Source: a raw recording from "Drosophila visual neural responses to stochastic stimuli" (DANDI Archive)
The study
The authors alter ion channel expression in single cell types of the fruit fly's motion-detection circuit and ask how the timing of excitatory and inhibitory inputs relates to the speed tuning of motion detection. Neurons in the optic lobe of living flies are imaged by two-photon microscopy during visual stimulation.

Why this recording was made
It is one of many in the collection, which includes control flies and flies with altered potassium channels in Mi1. This is a control female with no manipulation listed (Mi1_GC6f). Mi1 neurons, excitatory medulla inputs to the light-edge motion detector T4, express GCaMP6f (brighter when calcium rises; excitation 930 nm). One grey fluorescence panel. The clip is an excerpt (raw frames 5431-6210 of 11577), 0 to 59.69 s, 195 frames about 0.31 s apart, each averaging 4 raw frames at the stated 13 Hz (the series header says 3 Hz, taken to be an error), so faster changes are blurred. It is lightly smoothed, enlarged 2x, with fixed contrast; frames appear already motion-corrected, so jumps or black margins may occur. Stripes or uniform flicker are probably stray stimulus light. The stimulus during the clip is not stored; scale is not recorded. Nobody chose the clip for its content; it may be uneventful.

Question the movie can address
Does Mi1 fluorescence change during this minute, and if so where, when, and how synchronously across the field?

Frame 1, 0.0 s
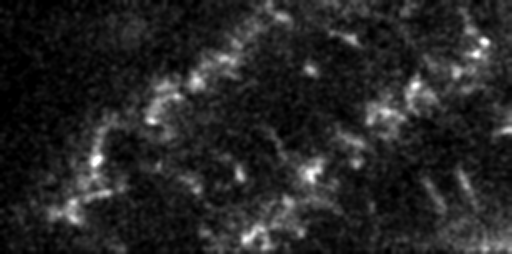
Mi1 neurons are columnar cells of the fly medulla, about one for each point in visual space. Each sends a neurite down through the neuropil and arborizes mainly in layers M1, M5 and M9-10. From other work, Mi1 receives input from the lamina neuron L1, whose glutamate is inhibitory; when light rises, L1 hyperpolarizes, Mi1 is relieved of inhibition and depolarizes, largely with graded potentials, and it excites T4 dendrites in M10 through acetylcholine. Mi1's potassium channels should help set how fast that excitation rises and decays, hence the interest in T4 speed tuning; this unmanipulated female provides the reference. GCaMP6f reports the calcium that follows depolarization, more slowly than the voltage itself.

Here the Mi1 arbors form two beaded, roughly parallel bands, with clumps that are probably terminals of individual columns. Sparse neurites cross the dark neuropil between them, and two thin parallel neurites run from beyond the second band toward a hazier zone that may be a third arbor layer. I cannot assign layer numbers with confidence. Calcium-dependent signal is modest and uneven, with a few bright varicosities, but one frame cannot separate active terminals from differences in indicator level, arbor thickness or focal plane.

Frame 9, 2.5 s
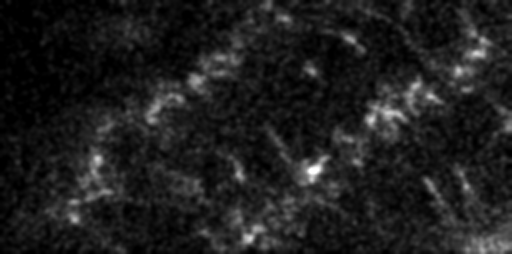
Mi1 arbors swing in signal together rather than column by column. Both bands dip near 0.9 s, recover by 1.2 s and fall again from 2.2 s, ending roughly a quarter below their start. Mi1 cells could produce such shared swings if brightness changed across their receptive fields, since L1 would release or inhibit many columns together, but with the stimulus unknown and only a couple of cycles, I would not call this a response.

The first band loses most, including its brightest varicosity, while the strongest terminal in the second band seems to hold. That terminal is already near the top of the display range, so its steadiness does not show that its column sees different light. Slight brain movement is also present: thin neurites between and beyond the bands sharpen, lengthen or fade over the same seconds, too fast for growth. The persistently bright varicosities probably reflect indicator amount or resting calcium more than brief activity.

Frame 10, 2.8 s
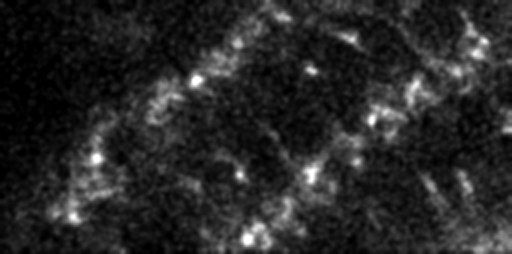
Mi1 arbors in both bands regain signal within one 0.3 s step, reversing the dimming that began near 2.2 s. The gain is about 45% in the first band and a third in the second, and nearly every arbor region joins it, including the terminals at both ends of the second band. A calcium rise shared by neighbouring Mi1 cells could do this: GCaMP6f can rise that fast, and a brightening stimulus would release many columns from L1 inhibition at once.

The strongest terminal in the second band changes least, as expected of a core already near the top of the display range. Some arbor outlines also change, with loops and branches appearing or vanishing and a thin neurite between the bands fading, so a small shift of the brain through the focal plane probably contributes. Movement alone explains a gain shared this widely less easily, because it should brighten some branches while others leave focus. A rise that recurs with stable arbor shapes would argue better for a visual response.

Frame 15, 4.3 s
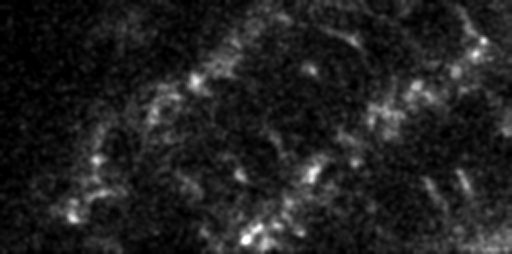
Mi1 arbors lose most of the gain seen at 2.8 s. In the first band, the varicosity on the lower limb stays bright through 4.0 s and then drops by more than a quarter in one 0.3 s step, while the band as a whole slides from 3.4 s and the second band falls less. If light fell across these columns, L1 would release more glutamate, Mi1 would hyperpolarize, and calcium would be pumped out or buffered. GCaMP6f, which falls over a few tenths of a second, could follow a drop this quick.

The last step fits that idea better than the earlier swings, because the varicosity, oblique branch and end terminal of the lower limb keep much the same arrangement as they dim. Elsewhere, branches in the second band still rearrange, and its terminal nearest the edge of the field stays bright. Focal shift therefore remains possible, and one fall cannot yet show whether the whole array is entering a different state.

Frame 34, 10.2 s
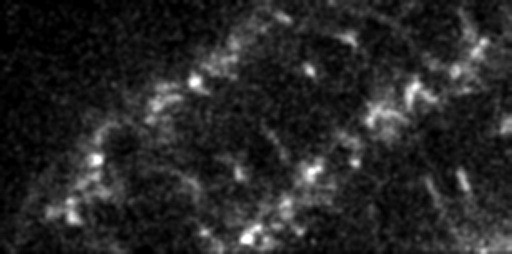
Mi1 arbors in both bands settle at a low level by 5.2 s, stay there for almost five seconds, and return to a high level by 10.2 s. Relative to the first four seconds the first band loses about 30% and the second about 20%; the lower-limb varicosity nearly halves, and a brighter sample at 7.4 s does not last. Such a field-wide low and return is what L1 would impose if light fell over a wide field and then rose: more glutamate, hyperpolarized Mi1 cells and less calcium, followed by release.

The recovery is quick and spans widely separated columns, from the lower limb of the first band to the terminals at the far end of the second. These arbors largely reappear where they were before the loss, so a change in calcium now explains the pair of steps better than a passage through focus. Movement continues underneath: small branches change shape and the two paired neurites exchange dominance, so single brief peaks remain hard to read. A second fall and rise at similar spacing would make a timed drive likely.

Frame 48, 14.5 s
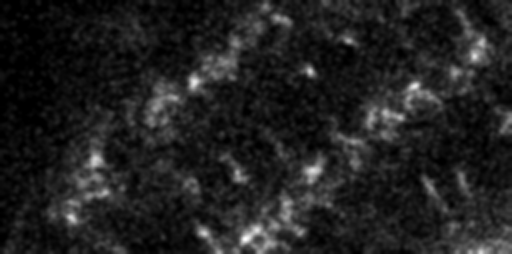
Mi1 arbors hold the regained high level until 14.2 s, then drop together at 14.5 s, losing about a quarter of their displayed signal in one 0.3 s step. Nearly every arbor region in both bands joins the fall, about ten seconds after the previous one. A common return of L1 inhibition would hyperpolarize many Mi1 cells at once in this way; a focal shift would have to dim both bands everywhere in the same step.

During the high level the arbors also swing together over fractions of a second, with shared dips near 11.7, 12.3 and 13.2 s. These could follow a fluctuating light, movement, or both. The thin neurite between the bands bends back and forth over the same seconds, too fast for remodelling, so the brain is certainly moving a little.

A diffuse patch outside the first band behaves differently. It brightens abruptly from 13.5 to 14.2 s and stays bright as the arbors fall. If that side is medulla cortex, it is probably an out-of-focus cell body with its own calcium rise, since no matching gain appears elsewhere.

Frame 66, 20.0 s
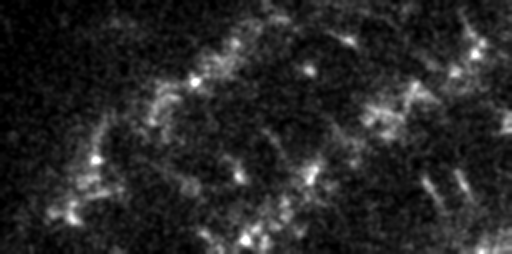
Mi1 arbors stay at a steady low level from 14.8 to 19.4 s, then rise together at 19.7 to 20.0 s. The first band gains more than half from its last low sample and the second about 40%, and nearly every arbor region joins within one or two samples. The rise comes about ten seconds after the previous one, and each low lasts about five, so a periodic drive is becoming likely. Relief from L1 inhibition across many columns would raise calcium this broadly and this fast.

Individual boutons still flicker within the low: at 19.1 s the first band's mid-band varicosity is bright while the lower-limb one is dim. Columns could differ in their light history, but the bouton between the bands and the paired neurites also fade and sharpen during these seconds, so small movements probably cause much of this local flicker.

The hazier zone gains only modestly, perhaps because out-of-focus light dilutes its change. The diffuse patch outside the first band stays bright from the low into the rise, so it does not follow the arbors.

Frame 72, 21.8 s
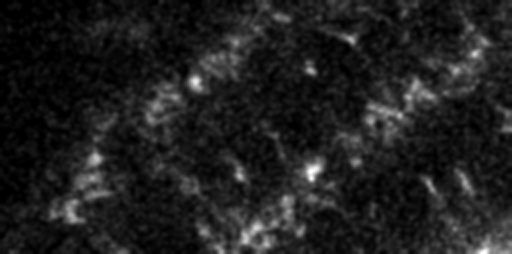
Mi1 arbors hold the raised signal for about 1.5 s before a shared dip at 21.8 s. The first band's lower-limb varicosity stays bright from 20.0 to 21.5 s, and several second-band terminals are strong around 20.6 to 20.9 s. Sustained depolarization of these columns would maintain calcium this long. The oblique branch beside the varicosity shortens and lengthens meanwhile, so some movement continues; the varicosity's steadiness hints that the bouton is thick enough to tolerate small shifts.

At 21.8 s both bands lose 15 to 20% in one 0.3 s step, and most arbor regions take part. The lower-limb varicosity dims most and loses its compact, round outline, whereas the first band's mid-band varicosity gains and the second band's strongest terminal, near the top of the display range, barely changes. A brief fall in light or a shift of the tissue could each cause this; the changed outline suggests movement at least locally. The arbors stay above the level of the preceding low in the second band, so one such sample does not show the raised state ending.

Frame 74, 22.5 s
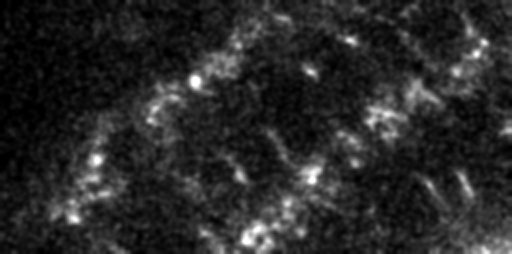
Mi1 arbors in both bands regain their raised level within 0.6 s, and the first band's lower-limb varicosity is compact and round again, so the 21.8 s dip interrupted the raised state without ending it. So quick a return of shape as well as brightness supports a brief movement in that part of the arbor, with a short fall in calcium also possible. The mid-band varicosity is already bright and compact at 22.2 s, whereas the lower-limb end terminal brightens mainly at 22.5 s.

Thin processes sharpen too: the paired neurites lengthen, and the neurite between the bands now reaches toward the second band's strongest terminal. It is probably the Mi1 axon supplying that column, coming into the imaging plane. That terminal gains with its neighbours, and the hazier zone brightens slightly, so the recovery is shared across the field. Calcium kept high by relief from L1 inhibition, seen through a tissue that shifts a little, explains the combination best.

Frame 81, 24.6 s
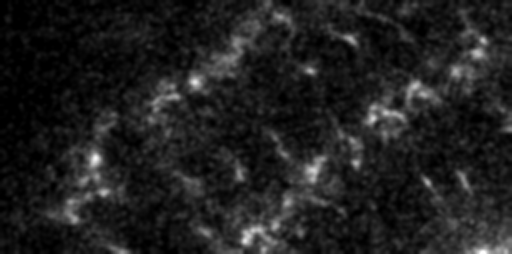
Mi1 arbors keep their raised level with shared swings until 24.3 s, then fall together at 24.6 s. The two brightest varicosities of the first band, several columns apart, strengthen together at 23.4 and 24.3 s and weaken together at 24.0 and 24.6 s. All arbor regions join the last fall, in which both bands lose over a fifth in one 0.3 s step. It comes ten seconds after the shared fall at 14.5 s, as the raised state again reaches about five seconds.

The return of both steps at this spacing points to a drive imposed on the whole array, most simply a stimulus that alternates every five seconds. When light falls, L1 would inhibit all these Mi1 cells at once and their calcium would drop.

The shorter swings are less clear. The neurite between the bands bends and straightens, the oblique branch breaks into spots and a thin curved process emerges at the first band's upper end, too fast for growth, so movement accompanies them. The array as a whole still changes level more than shape.

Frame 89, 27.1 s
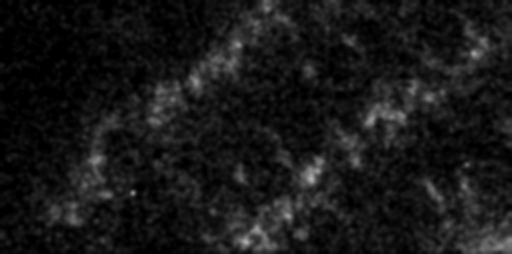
Mi1 arbors remain in the low state that began at 24.6 s, and the tissue then moves out of place at its end. Returned L1 inhibition would keep these cells hyperpolarized and their calcium low across both bands. Individual boutons still fluctuate: the first band's mid-band varicosity stays compact and bright to 26.2 s while the lower-limb one already weakens by 25.5 s. Such local differences are small beside the level shared by the array.

The further loss at 26.8 to 27.1 s is different. The lower-limb varicosity fades and breaks up at 26.8 s and the mid-band one follows at 27.1 s. A calcium fall should leave their outlines intact. Instead, the isolated bouton between the bands turns diffuse and its neighbouring neurite blurs, while the second band's strongest terminal remains distinct. Tissue leaving focus, or moving within the averaged frames, fits better.

The patch outside the first band, bright until about 23 s, has faded slowly through these seconds. Its gradual loss does not match either band, which supports a separate source, probably a cell body.

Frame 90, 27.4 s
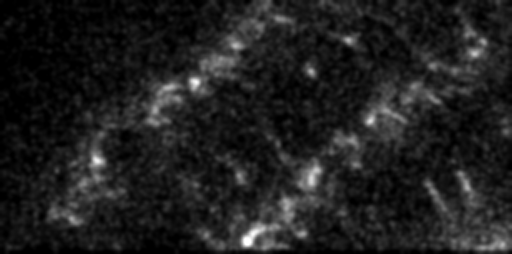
Mi1 arbors across the field regain compact outlines within one 0.3 s step, which supports the earlier reading that the extra loss at 27.1 s was mostly tissue movement. The first band's mid-band and lower-limb varicosities turn from diffuse patches into round, bright boutons, and the patchy arbor between them resolves into curved branches. The isolated bouton, the neurite between the bands and both paired neurites beyond the second band sharpen in the same step.

Relief from L1 inhibition could raise calcium in many columns this fast, but it would brighten blurred outlines without redrawing them. Here signal gathers into fine processes while some surrounding haze thins, as expected if the brain settled or returned to focus. Both bands recover only part of the level they had before 24.6 s, so the array is probably still in its low state.

The second band's terminal nearest the edge of the field gains most, along with a curved branch, while the band's strongest terminal gains by about a third. A local calcium rise is possible, but the changed shape prevents separating it from refocusing.

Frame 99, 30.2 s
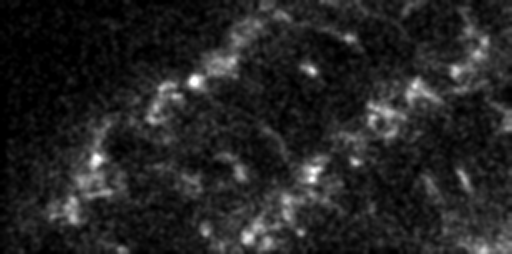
Mi1 arbors return to a raised level, the third shared rise. After staying low through 28.6 s, both bands gain at 28.9 s, drop back briefly at 29.2 s and then stay higher from 29.5 to 30.2 s, about ten seconds after the previous rise. The first band's two main varicosities, both halves of the second band and its strongest terminal all take part. Renewed relief from L1 inhibition would depolarize these cells together and build calcium, here over about a second rather than in one step.

Shape changes accompany the rise. In the half of the second band farther from the terminal at the field edge, one arbor resolves into branches and its neighbour forms a partial ring, probably one column's arbor curving around unlabelled processes. A process also enters beside the band by 28.9 s. Depth therefore still shifts, which may explain the stuttering start.

The terminal at the field edge loses its curved branch by 28.3 s, brightens at 28.9 s and dims again, so its 27.4 s gain now looks more like refocusing than a local calcium rise.

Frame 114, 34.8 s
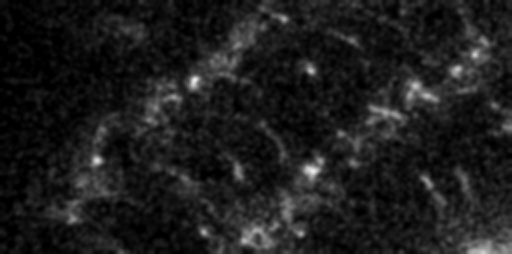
Mi1 arbors hold their raised level from 30.2 to 33.8 s, then fall together from 34.2 to 34.8 s. The first band loses almost 40% of its 33.8 s signal and the second about a third, with around nine in ten arbor regions falling in each of the first two steps. The raised state has again lasted about five seconds, and the fall comes ten seconds after the one at 24.6 s. Relief and then return of L1 inhibition over a wide field explains this rhythm well.

The lower-limb varicosity, the short branches beneath it and its oblique branch keep a similar layout while bright. By 34.8 s those short branches nearly vanish, but the paired neurites and the neurite between the bands remain visible, so fine branches probably sink below detection as calcium falls; small movement may add to their loss.

The diffuse patch outside the first band more than doubles at 31.1 s, while the arbors are already raised, and stays bright as they dim. If that side is medulla cortex, an out-of-focus cell body with a separate calcium rise is the likely source. A different tissue depth would not switch on this patch alone.

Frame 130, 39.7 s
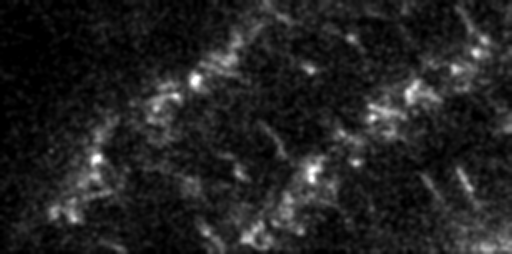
Mi1 arbors spend about four and a half seconds in the low state, then rise again across both bands at 39.4 to 39.7 s. A partial gain at 36.3 s fades over the next second and a half, and the signal is low again at 38.8 s. The final rise comes about ten seconds after the last one and is shared by nearly the whole array, as repeated relief from L1 inhibition would predict.

The second band offers a useful comparison. One terminal there shows the same bar-like branch and adjoining bouton at 38.2 and 39.7 s, but resembles an arc during the dip between them, so brief losses within the low state probably include movement out of focus. The nearby strongest terminal and the first band's lower-limb varicosity are brighter at 39.7 s than at 38.2 s, as a calcium rise at matched shape would make them.

The diffuse patch outside the first band fades gradually from about 38 s while the arbors stay low and then gain. It follows neither step of the arbors, so it is probably a separate cell body whose calcium is decaying.

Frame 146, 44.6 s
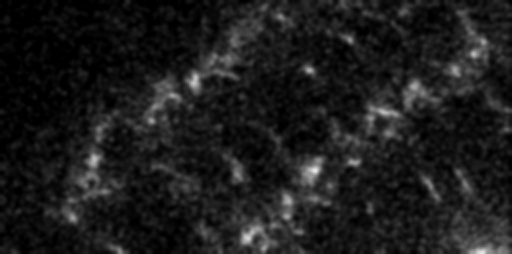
Mi1 arbors hold the raised level for just over four seconds, then fall together at 44.3 to 44.6 s, ten seconds after the previous fall. The first band's mid-band and lower-limb varicosities stay bright nearly throughout despite small shape changes around them, so many columns probably kept raised calcium. The level then drops by about 30% in both bands, with around nine in ten arbor regions falling in each step.

The second band's far half shows that shape survives the loss. Its arch-shaped terminal, neighbouring bar-like branch and boutons beyond keep much the same layout from 43.1 to 44.6 s while dimming, as expected if returning L1 inhibition hyperpolarized these Mi1 cells.

The hazier zone also dims, by about a fifth, so it takes part in this fall, and the second band's strongest terminal loses a little while broadening. In the first band, the mid-band varicosity loses its round outline as a thin branch emerges beside it, so some movement accompanies the step. The recurrence at a fixed interval makes a shared calcium fall the better explanation.

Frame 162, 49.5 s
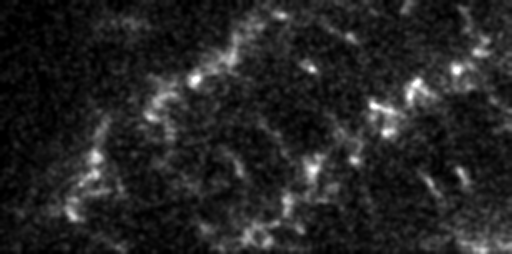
Mi1 arbors stay in the low state until about 48.9 s, then rise together by 49.5 s, ten seconds after the last rise. Both bands gain, and the first band's mid-band and lower-limb varicosities and end terminal brighten with the second band's arch and bar. Relief from L1 inhibition could depolarize these cells together.

The tissue also moves more here than at any other low so far. From 46.8 to 48.0 s several terminals change shape, the arch fills in while the bar fades, and one of the paired neurites weakens. Afterwards the bouton beside the bar is brighter, while the terminal at the field edge and the hazier zone are dimmer than in earlier cycles. A lasting tilt or change of depth explains these opposite changes, so part of the far half's gain comes from better focus and not from calcium alone.

The diffuse patch outside the first band switches on between 47.1 and 48.6 s, while the arbors are still low. It has risen abruptly before, each time alone and out of step with the arbors, which fits a cell body with its own slow calcium cycle.

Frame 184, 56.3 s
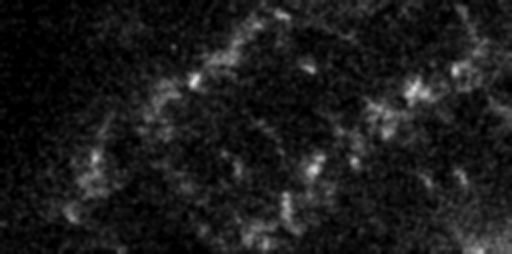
Mi1 arbors hold the raised level until about 53.5 s, then lose it in stages across both bands and are in the low state by 55.1 s. The loss begins at 53.8 s, when nearly all arbor regions dim together; the second band partly recovers at 54.2 to 54.8 s before both bands dim again. Sustained relief from L1 inhibition could maintain calcium for these four seconds, and its return about ten seconds after the previous fall would hyperpolarize the array again.

At 55.1 s many outlines survive: the arch, the bar with its bouton and a curved first-band arbor remain distinct while they dim, as a shared calcium fall predicts. The step is less clean than earlier ones. The tissue jolts at 52.3 s, and by 56.3 s the bar and curved arbor blur, the arch fills in and the branches below the lower-limb varicosity merge, so movement adds to the loss.

The hazier zone barely changes through this raised period and its end, unlike in the previous cycle. It probably sits at a different depth since the tissue shifted. The patch outside the first band fades only after the arbors begin to fall.

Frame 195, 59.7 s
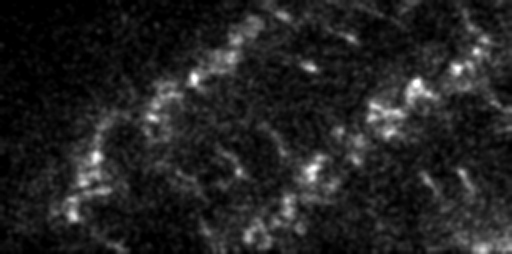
Mi1 arbors stay near the low level until about 58.8 s, with brief local brightenings, and then rise across both bands by 59.7 s. That final rise comes ten seconds after the last, although the clip ends before its full height. The arch-shaped terminal regains its two limbs by 56.9 s, which supports movement for the extra loss at 56.3 s. The first band's mid-band varicosity is strong at 57.8 s while the arch and bar-like branch are soft; these brighten later, and the second band's strongest terminal gains most at 59.7 s. Separate boutons and sharper neurites at the end show that refocusing contributes to these local differences.

Over the minute the arbors alternate between raised and low levels, about five seconds each, in both bands together and with their shapes preserved. Other flies of this study include clips with the same ten-second cycle. The pattern is therefore probably a visual response: L1 inhibition is lifted and restored over many columns, and Mi1 calcium follows with a sustained plateau, as it does during five-second full-field flashes in other work [PMC13211874]. Movement adds faster, local changes, but does not explain the cycle.

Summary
Mi1 neurons carry light-increment signals through the medulla column by column. From other work, brightening hyperpolarizes L1, less inhibitory glutamate reaches Mi1, and Mi1 depolarizes and excites T4 in layer M10. GCaMP6f reports the calcium that follows. Here Mi1 arbors form two beaded bands, probably M1 and M5, with a hazier zone beyond that may be M9-10.

The arbors alternate between two levels with a period of 10 s, about five seconds raised and five low. Raised periods run to about 4 s, then from about 10 to 14, 20 to 24, 30 to 34, 40 to 44 and 49.5 to 53.5 s, and a further rise has begun at 59.7 s. The raised level is about a quarter to a third brighter on the display scale, most steps take under a second, and the arbor pattern is nearly identical at both levels. Movement is superimposed: the tissue blurs at 27.1 s, shifts lastingly in depth or tilt around 47 s and jolts at 52.3 s, and fine neurites bend or vanish reversibly.

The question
Yes: Mi1 fluorescence changes strongly and regularly. It changes in both bands, in nearly every arbor region, and the bands follow the same time course, within the 0.3 s sampling as far as can be resolved. The hazier zone follows weakly and not in every cycle. Some boutons flicker locally, mostly through movement.

The cycle is probably a visual response. It has sharp steps at a fixed interval, preserves arbor shape, and appears in clips of two other control flies and one slowpoke-overexpressing fly. In one of those controls and the overexpressing fly its timing relative to the start of the recording agrees with this fly within about half a second, which an internal rhythm or random movement would not do. In other work, Mi1 calcium rises and holds a plateau during five-second full-field light steps [PMC13211874]. The stimulus is not stored, so I cannot say whether the raised periods were light, flicker or something else.

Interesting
1. The raised level is a plateau with little decay over about five seconds, so these Mi1 cells do not simply mark the onset of change. The plateau could reflect steady light or a fluctuating stimulus averaged by the indicator. Confidence is high for the plateau, low for its cause. Recordings aligned to the stored stimulus, with known light steps and flicker, would decide.

2. Within raised periods both bands also swing together over fractions of a second, without a clear change of average arbor shape. A fast fluctuating stimulus could do this, as could axial movement. Confidence is low. A calcium-insensitive red marker imaged at the same time would separate the two.

3. A diffuse patch outside the first band switches on abruptly at about 13.5, 31 and 47 s, stays bright for roughly six to ten seconds and fades slowly, out of step with the arbors. It is probably an out-of-focus cell body in the medulla cortex with its own calcium cycle; whether it belongs to an Mi1 cell is unknown. Confidence is moderate that it is independent, low for its identity. Focusing on it and tracing its neurite would identify it.

